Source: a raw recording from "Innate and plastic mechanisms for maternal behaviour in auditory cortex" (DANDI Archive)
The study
Virgin female mice can learn to retrieve isolated pups while co-housed with a mother and litter. The authors imaged calcium in excitatory or inhibitory neurons of auditory cortex while playing pure tones, pup calls, or calls morphed in tempo, to ask how much of the cortex's sensitivity to pup calls is innate and how experience and oxytocin shape it.

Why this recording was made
It is one of many, collected to compare responses across sounds, animals and experience. This C57BL/6 virgin female (NV58; also filed under NV63, same treatment group) was co-housed while slowed calls were played, and imaged 24 h after she first retrieved pups. Prototypical calls, with the most common interval between syllables, were played; sound times are not stored. Single grey panel: in vivo two-photon imaging of a calcium indicator (type not recorded) in excitatory neurons; a cell brightens as calcium rises with firing. The excerpt is raw frames 608-841 of 1220, 3.9 frames per second, 58.62 s. A 5-frame running mean (1.3 s) and light spatial smoothing blur fast events; fine flicker is photon noise. Contrast is fixed; motion and bleaching are uncorrected. Scale is not recorded; the picture may be rotated or mirrored.

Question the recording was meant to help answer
Which excitatory neurons, if any, change in brightness while prototypical calls are played, when, and how alike are repeated events?

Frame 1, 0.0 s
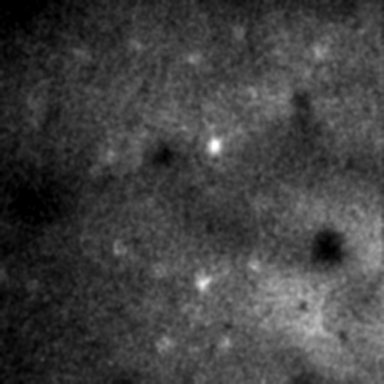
Excitatory neurons of auditory cortex, mostly pyramidal cells, sit here among a felt of dendrites and axons that also carries calcium indicator and gives the diffuse glow. When such a cell fires, voltage-gated channels admit calcium; the indicator brightens within a fraction of a second, then fades over roughly a second or more as pumps and buffers clear the ion. In awake rats, a sound typically drives high firing rates in fewer than 5% of auditory cortical neurons at any instant, and inhibition is one suggested reason [PMC2214813]. The recording asks which cells respond to prototypical pup calls in a female who has just begun retrieving, after co-housing with slowed calls.

At this moment most labelled cells look quiet, barely rising above the neuropil. One faint cell forms a ring, as expected when indicator fills cytoplasm but spares the nucleus. Two stand out: a compact, very bright body near the centre and an angular one below it, perhaps a soma with the base of a dendrite. One frame cannot say whether they are firing or simply hold much indicator or resting calcium; only a rise and decay would settle that. The round, dark gaps are probably blood vessels, which contain no indicator and shadow tissue beneath them.

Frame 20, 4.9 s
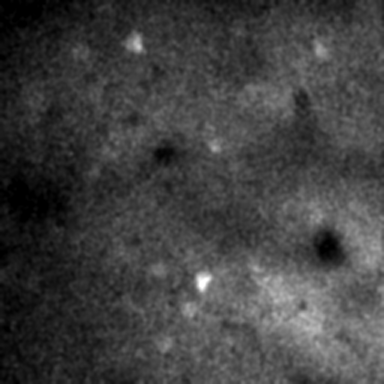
Activity passes from one small set of excitatory neurons to another rather than rising across the population. The compact central cell settles the earlier question: it loses most of its brightness, falling clearly between 1.5 and 2.6 s and then more slowly. Its calcium was therefore elevated, and pumps are now clearing it. A decline lasting several seconds probably reflects a preceding burst, or firing that tapered off, rather than a single spike.

Meanwhile the angular cell first loses about 40% of its signal, then rises steeply from about 2 s to a peak near 3.1 s. It dips at 4.1 s and is climbing again by 4.9 s, so it probably fires at least two bursts, the second before calcium from the first has cleared. A fainter neighbour just below it emerges from about 3.3 s, peaks at 4.4 s and is already fading, a briefer event. Far from both, the left-hand cell of the upper group rises from about 4.1 s and is bright by 4.9 s.

These staggered onsets, with vessels holding their outlines, argue against a global brightness change. Without sound times, evoked and spontaneous firing cannot be separated.

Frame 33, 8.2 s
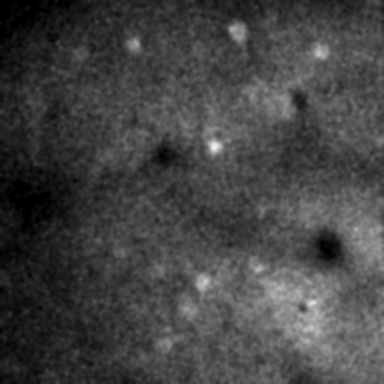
Activity changes hands again. The angular cell and the left-hand cell of the upper group clear their calcium while two other excitatory neurons begin to fire. The angular cell stays bright to about 5.4 s, then fades over nearly 3 s, probably because firing has stopped or slowed and pumps are removing calcium. As its glare falls, a thin process shows below the soma, supporting the earlier guess of a dendrite base.

The compact central cell reaches its low near 5.4-5.9 s, recovers slightly, then brightens sharply between 7.2 and 8.2 s: a second event in the same neuron. In the same second, a previously invisible cell near the upper edge appears at 7.7 s and is bright by 8.2 s. Such close onsets in distant cells could reflect shared input, perhaps a call, but one coincidence, blurred by the 1.3 s averaging, cannot establish that. The vessels keep their outlines and other cells fall, arguing against a global brightness change.

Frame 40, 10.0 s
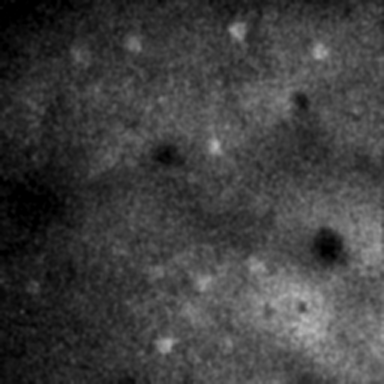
Two excitatory neurons clear calcium together after their near-simultaneous onsets while another begins to fire. The compact central neuron peaks near 8.4 s and loses about half its rise by roughly 9.7 s, a decay much like that of its first event. The upper-edge cell that appeared at 7.7 s peaks at 8.7 s and has lost about a third of its brightness by 10.0 s. Both falls are smooth and confined to the somata, as expected when pumps remove calcium. The angular cell keeps fading.

A bright speck beside the small gap in the neuropil at lower right fades between 8.7 and 9.7 s. It may be a bouton or dendrite segment losing calcium, or one that slips slightly out of focus. The vessels and surrounding neuropil show no clear common shift, so focus is a weak explanation for the somatic changes. In other work, somata about 10 µm wide change little with axial shifts of a few microns, whereas boutons change a lot [PMC7318612].

The cell near the lower edge is the best candidate for new firing: it keeps brightening from about 9.2 to 10.0 s. A faint cell far to its left rises with it, from about 9 s. There is still no population-wide response.

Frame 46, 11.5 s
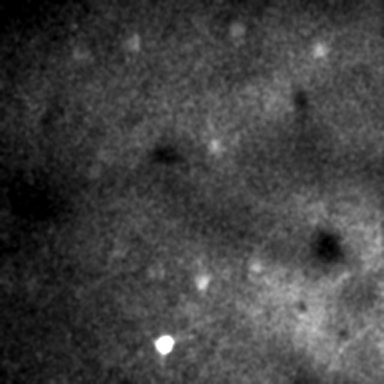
The excitatory neuron near the lower edge now fires strongly, confirming it as the best candidate. It brightens steeply from about 10.2 s and by 10.8-11.0 s exceeds the display range, so its true peak and any further rise cannot be read. At 10.8 s its rim outshines its centre, as expected for calcium indicator in cytoplasm around a nucleus. Such a large rise, confined to one soma, probably reflects a burst admitting calcium faster than pumps remove it; a focal shift would have changed its surroundings too.

The angular cell starts a new event from about 11.0 s, roughly doubling its brightness by 11.5 s. Its outline sharpens as it brightens, as expected when calcium fills the soma and the base of its process. Vessels and neighbouring somata stay in place, so firing explains this better than focus. The upper-edge cell that appeared at 7.7 s fades smoothly towards its starting level, as pumps clear its calcium, while its right-hand neighbour stays bright. The faint cell at far left, which rose with the lower-edge neuron, is already dimming. Activity remains sparse.

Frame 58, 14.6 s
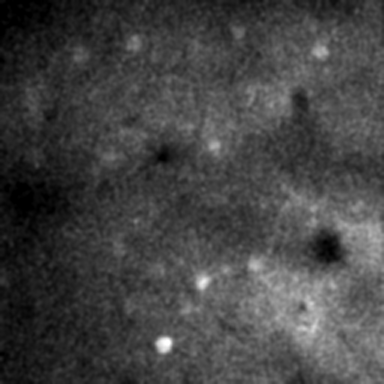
The lower-edge excitatory neuron begins to clear the large calcium load from its burst. Its clipped core shrinks from about 12 s and is gone soon after 14.3 s, so some of the soma stays above the display range for about 3.5-4 s. So slow a return suggests prolonged firing or a load that pumps take seconds to remove, but the capped peak hides the true decay.

The angular cell rises to a maximum around 12.5-12.8 s, then falls by about a third by 14.1 s. That rise and fall confirms the repeat event seen starting earlier. Like its first activity it lasts a few seconds, and its peak is similar, although both touch the display ceiling.

The compact central cell reaches its low around 13.6 s, almost lost in the neuropil, then brightens again from about 14 s. No common shift of vessels and somata accompanies this start, though some fine neuropil structure brightens beside the older gap at 14.1-14.6 s. Renewed firing is the likelier cause, but the rise is still small. The upper cells change little, and activity remains sparse.

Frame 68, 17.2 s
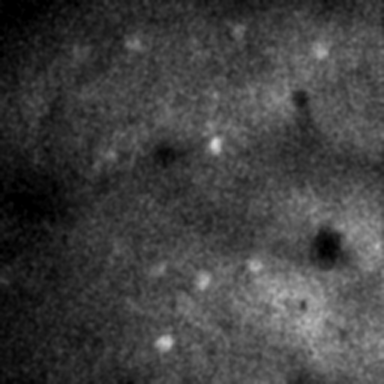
The compact central neuron fires its third event in two stages, while the lower-edge neuron goes on clearing its burst. The central cell continues the rise begun near 14 s, levels off around 14.8-15.4 s at about half its eventual height, then brightens again from about 15.9 s and is still bright at 17.2 s. Such a stepped, three-second climb differs from its abrupt onset at 7-8 s. It suggests firing spread over several seconds, with spikes adding calcium faster than pumps remove it.

The bright speck beside the older gap vanishes between 15.4 and 15.9 s, as a bouton or dendrite loses calcium or leaves focus. Vessels and other somata do not shift with it, and the central cell rises on both sides of that moment, so calcium entry explains its brightening better than focus.

The lower-edge neuron drops steadily below the display ceiling, still above its surroundings more than 6 s after its onset, consistent with slow clearance of a large load. The angular cell also dims smoothly, as expected from clearance after its 12.5 s peak, though its rounder outline may include some loss of focus. The upper cells show no clear new rise, so activity remains sparse and unsynchronised.

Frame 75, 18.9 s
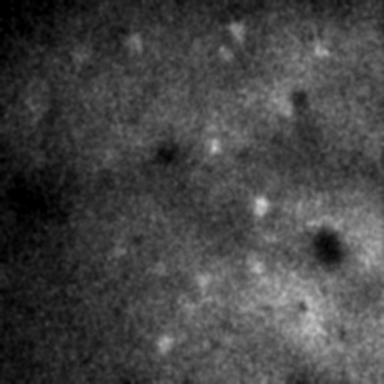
A previously silent excitatory neuron, between the compact central cell and the large vessel, probably begins to fire. It is indistinguishable from neuropil at 17.9 s, faint at 18.4 s and bright by 18.9 s, with no peak yet. Averaging stretches any abrupt onset into such a ramp, so calcium may have entered faster than it appears.

The tissue also shifts depth between 17.9 and 18.4 s: fine processes appear around the upper right cell, the streak left of centre fades, and the large vessel changes outline. Two neighbouring upper-edge cells emerge in that same step and then level off, so focus could explain them. The new neuron keeps rising afterwards, which favours firing, although only a later decay would settle it.

The compact central neuron dims from about 17.9 s, as expected if its probable third event is ending. The angular and lower-edge cells also weaken, through clearance, lost focus or both. Activity still moves between a few cells.

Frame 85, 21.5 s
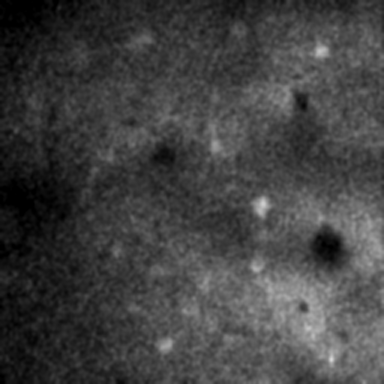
The newly active neuron, between the compact central cell and the large vessel, passes its peak and begins clearing calcium. It brightens to 19.5-19.7 s, then dims by 20.2 s, before the main depth shift of this interval. That order supports the firing suspected earlier. The fall is only partial, and the cell stays bright at 21.5 s, so firing may be continuing at a lower rate or calcium may still be leaving.

The compact central neuron is almost lost by 20.2 s, completing the decline of its probable third event. The lower-edge neuron barely changes, so its calcium is probably near a resting level or clearing very slowly.

Between 20.2 and 20.7 s the tissue shifts again. Fine processes beside the large vessel and around the angular cell disappear, a new bright speck appears in the neuropil at far lower right, and a small cell below the new neuron sharpens into a ring. The upper right cell becomes rounder and clearer in the same step, so focus could explain it. The upper-edge pair fades, starting earlier, perhaps through clearance, focus or both. No new firing is convincing.

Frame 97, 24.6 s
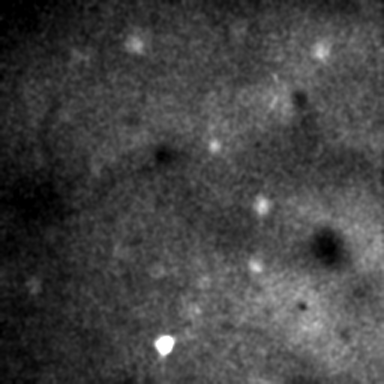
The lower-edge excitatory neuron fires strongly again, repeating its earlier event after 13-14 s. It is dim until 23.6 s, bright by 24.1 s and above the display range by 24.6 s. That rise far exceeds anything in its surroundings, so another burst is the best explanation. Both events reach the display ceiling, so their amplitudes cannot be compared, and this one's decay is still to come.

The neuron between the compact central cell and the large vessel, which had only partly cleared its calcium, rebrightens from 22.0 s, peaks around 23.0 s and then dims steadily. Renewed firing on top of residual calcium fits, and supports the earlier idea that it had not fallen silent.

Several cells brighten modestly within about half a second of the burst: the compact central cell, the small cell below that neuron, the left-hand cell of the upper group, and the faint cell at far left. That last cell also rose with the lower-edge neuron near 10 s. Vessels and neuropil show no clear common shift at this moment, so shared input is possible, though so loose a coincidence could arise by chance. Most cells remain quiet.

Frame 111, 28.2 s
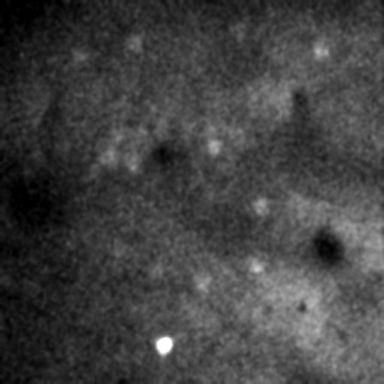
The lower-edge excitatory neuron carries a sustained calcium load. It is still above the display range at 28.2 s, about 4 s after its second rise. Its first event had almost left that range by the same point, whereas a large clipped core remains now. The core shrinks from about 25.6 s, so clearance has probably begun. The second event thus outlasts the first, probably through longer firing or a larger load. Around 25 s a thin process shows at the base of the soma, as expected if calcium also rises in a proximal dendrite or axon.

The neuron beside the large vessel dims smoothly across the whole interval, as expected when firing stops and pumps clear calcium. The upper-left cell and the faint far-left cell, which rose with the burst at 24.1 s, fade too.

A previously invisible cell just left of the central vessel probably begins to fire: it rises from about 26.4 s and peaks at 28.2 s, with no shift of the vessel beside it. A second body farther left emerges from about 27.9 s. The compact central cell and the small cell dim and partly recover, and the angular cell becomes faintly visible; these changes are too small to call firing.

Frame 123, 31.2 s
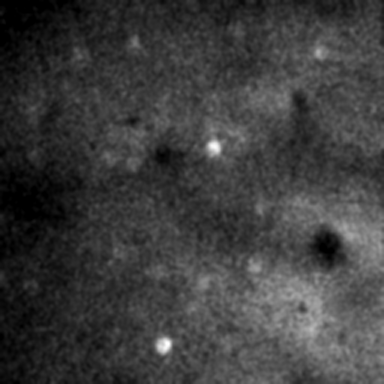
The compact central excitatory neuron fires again, giving the cleanest of its repeated events. It changes little until 28.7 s, then brightens, peaks around 29.7-30.2 s and has begun to dim by 31.2 s. The vessels and surrounding tissue hold still, so calcium entry through firing is the best explanation. Its onset follows the start of its third event by about 14 s, close to the spacing of the lower-edge neuron's two bursts. The rise at 7-8 s came only about 7 s before that third event, however, so no regular rhythm is established, nor any link to calls.

The lower-edge neuron now clears its long calcium load: it stays near the display ceiling until about 30 s, then dims visibly, still well above its surroundings. The neuron beside the large vessel sinks almost into the neuropil, completing its decay. Of the two faint cells left of the central vessel, the nearer holds some brightness to about 30.5 s and then weakens, while the farther fades sooner. Their rise and decay, with no common shift of the tissue, suggest weak firing. Activity remains sparse.

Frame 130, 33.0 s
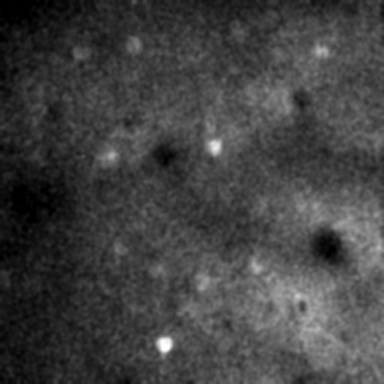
Several excitatory neurons brighten within about two seconds, led by a cell left of the central vessel. It was one of the faint bodies noted there earlier; it rises from about 32.3 s and stands out as a soma by 32.5-33.0 s, while its neighbour nearer the vessel stays dark. That contrast between adjacent cells, with the vessel in place, favours firing over focus, though only a later decay would make it convincing.

The left-hand cell of the upper group rises a little earlier, from about 31.2 s, roughly doubling to a peak near 32.0 s before fading. It is a weaker version of its events at 4-5 and 24-25 s. The compact central neuron dims to about 32.3-32.5 s, as expected when pumps clear calcium after its latest event, then levels off and brightens slightly. The lower-edge neuron stops clearing and rises again from 32.3 s, briefly touching the display ceiling, perhaps through added spikes on residual calcium. Shared input could explain this loose grouping, but unsynchronised firing of a few cells would look much the same, and sound times are missing.

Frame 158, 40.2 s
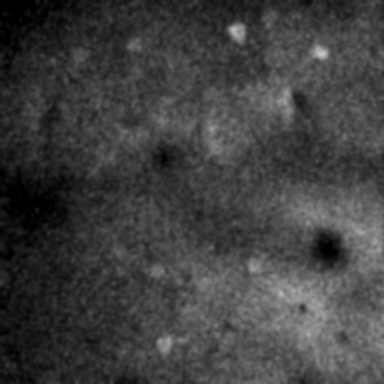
An upper-edge excitatory neuron probably fires as the earlier active cells clear their calcium. It is barely visible at 37.9 s, bright with a tapered soma by 38.9 s, and slightly dimmer at 40.2 s, much as in its event at 8-9 s. Tissue beside the upper-right vessel brightens in the same step, through active processes or a slight change of focus, but this soma's much larger rise favours calcium entry.

The lower-edge neuron clears its second load steadily, with no third burst visible around 37 s, when its earlier 13-14 s spacing would have predicted one. That weakens any case for a regular rhythm. The compact central neuron dims by 35.3 s, brightens modestly to a peak near 36.7 s, then merges into neuropil by 40.2 s. The left-hand cell of the upper group brightens at almost the same time, from 35.6 s to a peak at 36.6 s. No common tissue shift accompanies them, so weak firing in both is likely.

The candidate left of the central vessel peaks near 33.3 s and falls back within about a second. That rise and decay make its firing more convincing. Activity remains sparse.

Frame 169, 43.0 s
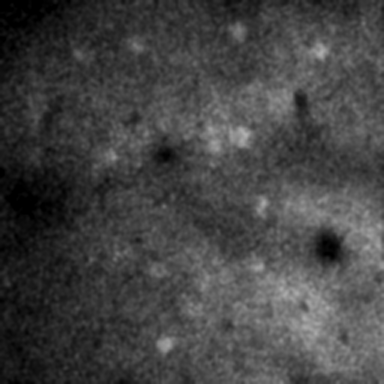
Two excitatory neurons begin to fire together as the upper-edge cell clears its calcium. The upper-edge cell dims steadily from 40.2 to 43.0 s; the smooth decay supports the firing suspected earlier. The brighter central body that stands out by 43.0 s is not the compact neuron but a neighbour about two cell widths from it, toward the upper-right vessel, and barely visible before. Its rise falls almost entirely after 42.5 s. The neuron between the centre and the large vessel is faintly visible from 41.5-42.0 s, then brightens most in the same final half second. The cell left of the central vessel also starts to rise.

The compact neuron itself shows only as a fainter body at its old place, brightening slightly from about 41.7 s after nearly vanishing.

Shared input could recruit these cells together, perhaps a call. The vessels and other somata hold their positions, so a focal shift is unlikely to be the cause, but only later decays can confirm firing. The lower-edge neuron barely changes, so there is still no population-wide response.

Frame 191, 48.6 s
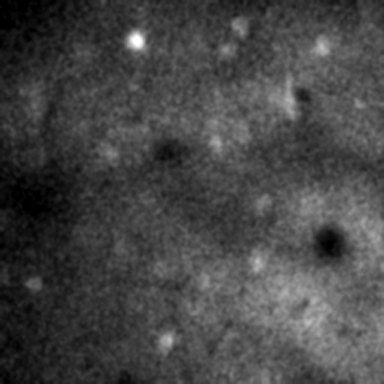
An upper-left excitatory neuron fires strongly just as three others finish a closely timed event. The central neighbour of the compact neuron and the cell between the centre and the large vessel both peak around 44.0 s, then dim by 44.8 s. The cell left of the central vessel peaks about half a second later and then fades. These decays, with the tissue steady, support the firing suspected at 43.0 s. Shared input, perhaps a call, could explain the grouping, but sound times are missing.

The upper-left cell, which brightened more weakly several times before, is faint at 43.0 s, bright by 44.8 s and near or above the display ceiling from 45.8 s. It dips around 47 s and recovers, so a burst followed by further firing is likely.

A cell near the lower left and the lower-edge neuron brighten together from about 46.3 s, peak near 47.4 s and then dim. The same pair rose together near 10 and 24 s, which favours weak shared firing over drift.

From about 48 s the tissue slips sideways and probably in depth. By 48.6 s it has moved about a quarter of a soma's width, while a process beside the upper-right vessel and a small upper-edge cell come into view.

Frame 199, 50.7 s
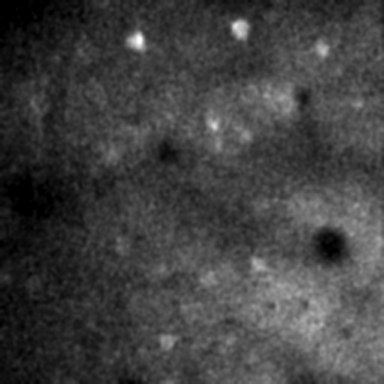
An upper-edge excitatory neuron fires strongly while the upper-left cell starts to clear its calcium. The upper-edge soma is faint at 48.6 s, bright by 49.4 s, peaks near 49.7-49.9 s and is slightly dimmer by 50.7 s. The tissue slips during the rise, reaching about a third of a soma's width at 49.4 s before starting to creep back, and focus changes as well. The increase still far exceeds its surroundings while its near neighbour fades, and the cell fired similarly at 8-9 and 38-39 s, so calcium entry is the better explanation.

The upper-left cell stays bright to about 49.9 s, then dims modestly and looks more angular, suggesting slow clearance plus some change in focus.

A compact body near the centre, above the position of the compact neuron and separate from it, emerges at 50.4 s and brightens by 50.7 s. It may be firing, but the tissue is still settling, so focus could reveal it; its decay is needed. The lower-left and lower-edge cells weaken through clearance, movement or both. These staggered onsets again argue against a population-wide response.

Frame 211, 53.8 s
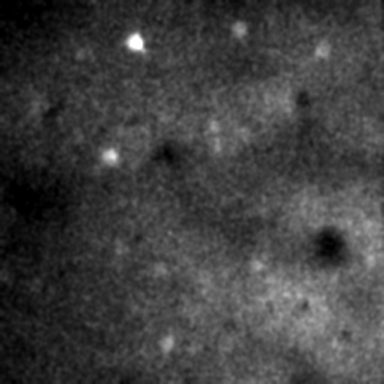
The excitatory neuron left of the central vessel fires strongly, while the upper-left cell adds firing to calcium it had not yet cleared. By position, the first is probably the candidate seen earlier. It is faint at 50.7-51.2 s, rises to a peak around 52.2-52.7 s and is dimmer by 53.8 s. Bright specks beside the upper-right vessel reveal a depth shift at 51.2-51.7 s, but they vanish by 52.7 s while this soma stays bright, so calcium entry explains its rise better than focus.

The upper-left cell rebrightens from about 51.7 s and reaches the display ceiling, ending the clearance seen earlier; renewed spiking is likely, though the ceiling hides its size. Their overlapping rises could reflect shared input, but the upper-edge cell meanwhile dims steadily, as pumps clear its load.

The compact body near the centre peaks around 51.2 s and fades by 52.2 s, nearly in step with the specks, so its firing remains uncertain. Activity stays sparse.

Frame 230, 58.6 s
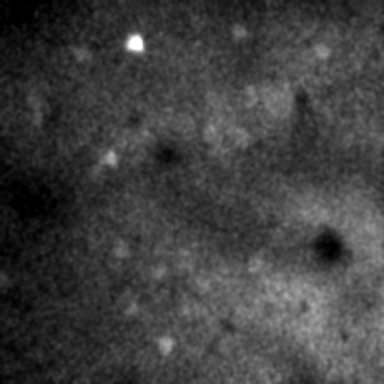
The excitatory neuron left of the central vessel fires again before its previous load has cleared: it dims to 54.5 s, rebrightens to a peak near 56.1 s, then fades. The central neighbour of the compact neuron rises from about 55 s, peaks with it and fades by 57.9 s. These two also brightened together near 43-44 s, so repeated shared input looks more plausible, though two coincidences are few and the cell left of the vessel fired alone at 52 s. The cell beside the large vessel, which joined them at 44 s, stays quiet this time. The compact neuron itself stays near neuropil level.

The upper-left cell stays above the display range throughout, so continued firing or slow clearance is likely. The upper-edge cell keeps clearing. A small, sharp body at lower left, separate from the earlier lower-left cell, appears at about 56 s, peaks near 57 s and weakens by 57.9 s, through brief firing of a cell or process. The tissue has nearly crept back to its earlier place and moves little here, so the late fading mostly reflects calcium clearance.

The excerpt ends with sparse, variable activity and no population-wide response.

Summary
Firing admits calcium through voltage-gated channels, indicator brightness rises, and pumps then clear the ion over seconds. Over 58.6 s, activity passed between a few excitatory neurons while most stayed near neuropil level. The compact central neuron was bright at the start, cleared, and fired again near 7-8 s, from 14 to 17 s in two stages, and at 29-30 s. The lower-edge neuron burst from about 10 s and 24 s, exceeding the display range for roughly 4 s and 7 s. The neuron beside the large vessel was active from about 18 to 23 s and again near 44 s, at about three-quarters of its earlier height. An upper-edge neuron fired near 8, 39 and 50 s. Later, the upper-left cell (from about 44 s) and the cell left of the central vessel (44, 52 and 56 s) dominated. The central body active at 44 and 56 s is a separate neighbour of the compact neuron.

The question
The movie answers this partly. It shows several excitatory neurons changing: the compact central cell (0.0 versus 14.6 s), lower-edge cell (14.6 and 24.6 s), cell beside the large vessel (24.6 s), a central neighbour (43.0 s), and the upper-left cell and the cell left of the central vessel (58.6 s). Repeats are only loosely alike. The upper-edge neuron's three main events share an abrupt rise and lose half their height in 2.3-3.1 s, but their peaks differ. The compact neuron rose abruptly in some events and in steps in another. The upper-left cell gave weak, brief events near 5, 25, 32 and 37 s before its long one. The lower-edge neuron's second event stayed clipped about twice as long as its first. No cell kept a regular rhythm, and the active set changed between events. Clipping hides peaks, averaging blurs onsets, and tissue movement near 20 s and after 48 s contaminates weak changes. Without sound times, the movie cannot show that any event was evoked by a call.

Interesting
1. The upper-left neuron stays near or above the display range from 45.8 s to the end, apart from dips near 47 and 51 s. This could mean repeated or sustained firing, slow clearance, or impaired calcium handling in a heavily expressing cell; nuclear filling by indicator is a known correlate of such stress [PMC4177405]. Its earlier events cleared within seconds, which favours firing. The prolonged elevation is fairly certain; its cause is not. Unclipped data, cell-attached recording and checks for nuclear indicator would help.

2. The cell left of the central vessel and a central neuron brightened together near 44 s and 56 s. The lower-edge and far lower-left cells rose together near 10, 24 and 46 s. Such pairs may share input, perhaps from calls or a spontaneous network event. Confidence is low: the coincidences are few, and the largest number of cells rising at once is no more than independent events would give. Stimulus times, silent trials and longer recordings would test it.

3. The tissue moves in brief episodes. Fine structures change near 20-22 s, and from about 48 s the field slips by up to a third of a soma's width, then creeps back. These may be the animal's movements; in other work, auditory cortex mostly shows reduced spiking during movement [PMC6751373]. The late slip is certain and the depth component likely; the link to behaviour is a guess. Body video, pupil tracking and a calcium-insensitive second label would separate movement, arousal and focus.

